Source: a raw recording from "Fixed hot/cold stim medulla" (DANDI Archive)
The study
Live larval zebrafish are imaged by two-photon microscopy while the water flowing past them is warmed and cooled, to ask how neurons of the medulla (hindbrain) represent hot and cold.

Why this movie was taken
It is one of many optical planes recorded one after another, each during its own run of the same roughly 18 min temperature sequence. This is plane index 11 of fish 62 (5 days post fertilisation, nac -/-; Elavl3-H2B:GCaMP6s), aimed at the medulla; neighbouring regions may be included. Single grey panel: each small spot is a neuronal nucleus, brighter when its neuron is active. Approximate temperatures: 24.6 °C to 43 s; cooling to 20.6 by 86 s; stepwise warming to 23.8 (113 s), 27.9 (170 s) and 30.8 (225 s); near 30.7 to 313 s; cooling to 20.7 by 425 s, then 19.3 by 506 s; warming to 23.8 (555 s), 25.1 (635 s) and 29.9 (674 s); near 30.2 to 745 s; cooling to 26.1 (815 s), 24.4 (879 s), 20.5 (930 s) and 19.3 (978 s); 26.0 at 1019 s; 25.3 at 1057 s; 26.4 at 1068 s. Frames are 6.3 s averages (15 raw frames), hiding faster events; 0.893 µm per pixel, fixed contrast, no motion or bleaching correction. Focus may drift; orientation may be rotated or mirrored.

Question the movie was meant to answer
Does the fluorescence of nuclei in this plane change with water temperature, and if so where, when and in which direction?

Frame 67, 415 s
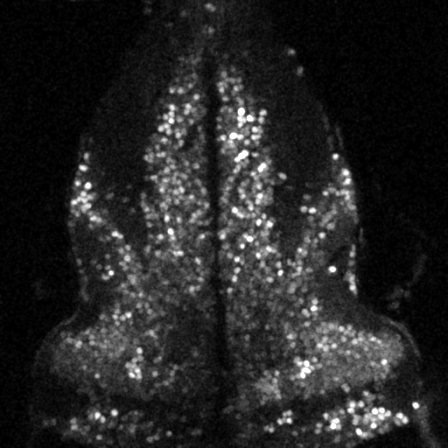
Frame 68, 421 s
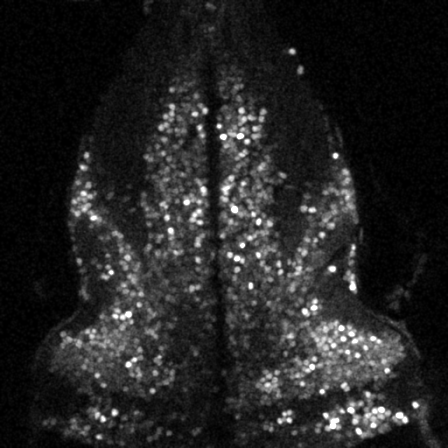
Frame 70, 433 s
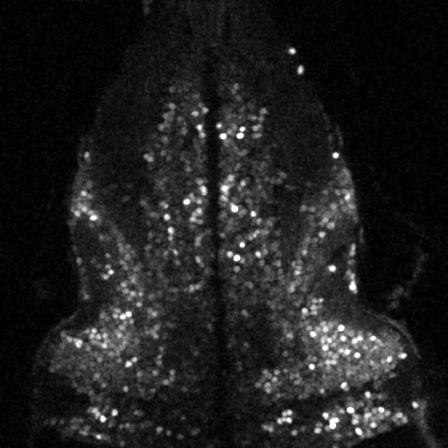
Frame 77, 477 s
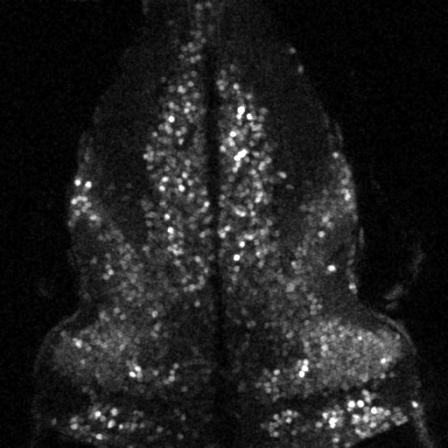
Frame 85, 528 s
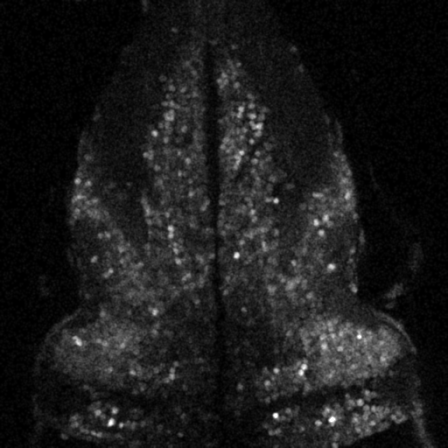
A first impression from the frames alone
Column bouts have different company in cold and temperate water. At 69-88, 415, 911, 942 and 974 s column activity accompanies raised lateral, midbrain and cerebellar signal. At 547, 609, 635 and 1068 s, near 24-26 °C, the columns are bright while the cerebellum and lateral clusters stay low. The 691-710 s heat burst also leaves the cerebellum low. Cold may move the hindbrain into another state, for example by adding neuromodulatory or sensory drive, and not merely increase the number of bouts. The temperate pulses sample another depth, which could hide cerebellar and lateral cells.

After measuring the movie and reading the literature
Cold lifts cerebellar signal around medial hindbrain pulses
In one larval zebrafish, brief pulses of the medial hindbrain occur in cold and temperate water, but in the cold they sit on a raised cerebellar and midbrain level, while the pulse itself adds about the same there; whether the pulses are swims was not recorded.

Limits first. Only 1 of 10 temperate pulses lies at the depth of the cold pulses, no movement was recorded, and temperature and pulse rate change together. These prevent a firm answer on whether cold alters the state of the hindbrain.

The first reader saw medial columns light up in cold and temperate water, with cerebellum, midbrain and lateral clusters bright beside them only in cold. With pulses picked by one rule, the left cerebellum separates them completely: 6 of 6 cold pulses at or above 0.62, 10 of 10 temperate at or below 0.55. Midbrain nearly does; right cerebellum and right lateral cluster overlap. The heat burst also leaves the cerebellum low. In depth-matched frames the left cerebellar and midbrain contrast remains, but at modest column levels the right cerebellum and lateral clusters hardly differ. So the observation holds for two regions and only partly for the rest.

What does a pulse add? In cerebellum, midbrain and right lateral cluster, the increment per unit of column pulse does not differ between cold and temperate water (p 0.77-1.0, 6 against 10 pulses). Small numbers mean moderate differences could be missed. The left cerebellum and midbrain stand far above what the column history predicts from temperate water (37 of 37 and 35 of 37 cold frames). For these two, a cold-related level with pulses riding on it is the best account. For the right cerebellum and left lateral cluster, pulses that are larger and closer together in cold explain most of the level. A slower decay in cold could extend this to the others.

One result speaks for a change in recruitment. The left lateral cluster adds more per pulse in cold: 0.23 against 0.09 here, and in plane 14 more than 0.15 in 9 of 10 cold but 0 of 8 temperate pulses. It is one fish and one side, without good depth matching. Plane 14 also disagrees on midbrain increments.

Could processing produce it? Fixed contrast and a 0.05% saturation rate do not. One optical plane does contribute through focus change. The 6.3 s average merges bouts, hides their number and order, and can make several bouts look like one stronger pulse. Neuropil rises only 7-10% in cold, so uniform brightening is not the cause.

Higher mean level in cold repeats in 4 of 4 other movies quantified, including two other fish, without depth matching. Temperature, motor and mixed neurons are already known (PMC10310322). What is left is a modest, unconfirmed detail about increments per pulse.

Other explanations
1. Pulse summation: cold pulses are larger and closer together, and slow decay lifts the level. Good for right cerebellum and left lateral, poor for left cerebellum and midbrain with temperate kernels; a slower decay in cold would rescue it. 0.2.
2. The reader's reading, cold changes what each bout recruits. Not seen for cerebellum, midbrain or right lateral; seen for left lateral in two planes, without adequate depth matching. 0.12 as the main account.
3. Focus change. 9 of 10 temperate pulses are at another depth. Depth-matched frames keep the left cerebellar and midbrain contrast, though smaller at low column level. As the whole account 0.06.
4. Indicator or calcium clearance in cold. Neuropil up only 7-10%, outside the fish unchanged, and 25-47% of cerebellar nuclei up by more than 0.5 log2, so not uniform brightening; slower decay is not excluded. As the whole account 0.07.
5. The 415-421 s surge as a separate brain-wide event: may explain that example, not the other five cold pulses.

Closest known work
PMC10310322 (opened, passages), the nearest: whole-brain imaging of larval zebrafish with temperature and behaviour; temperature-driven, behaviour-driven and mixed neurons, behaviour neurons enriched in hindbrain, medial hindbrain swim-start neurons, heating and cooling clusters. Same: temperature and motor signals coexist. Left as new: a comparison of cerebellar, midbrain and lateral increment per medial pulse between about 20 and 25 C, not seen in the passages read.
PMC12151342 (opened, passages): mixed temperature and motor coding at 25-28 C; no cold range.
PMC8996001 (opened, passages): cooling to 11 C gives a hindbrain and pretectal calcium surge, put down to possible failure of clearance or spreading depolarisation. Same: calcium rises on cooling. Differs: colder and wave-like.
PMC6134141: search abstract only. PMC7499301 was an unrelated paper, PMC12262466 gave no match, PMC5985529 was unavailable.

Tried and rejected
- Single-frame drop-outs as a focus test: high scores are dim frames between two pulses; not informative.
- Texture correlation including columns: confounded by activity, repeated outside them; the repeat still contains active cerebellar and lateral nuclei, so it is an imperfect depth measure.
- Cold x column interaction: adds 0.00-0.02 to R2.
- Left cerebellar slope is lower in cold over all frames (-0.02 vs 0.06) but not by pulse.
- Warm-water right lateral coupling is higher (0.29 vs 0.00): a difference against simple addition across all temperatures, at another depth and with small pulses; not resolved.
- Plane 14 midbrain slope 0.02 cold vs 0.39 temperate, and depth-matched left cerebellum 0.80 vs 0.51: both against equal increments there.
- Fish 88 and 90: no short column pulses in both ranges; slopes too wide.

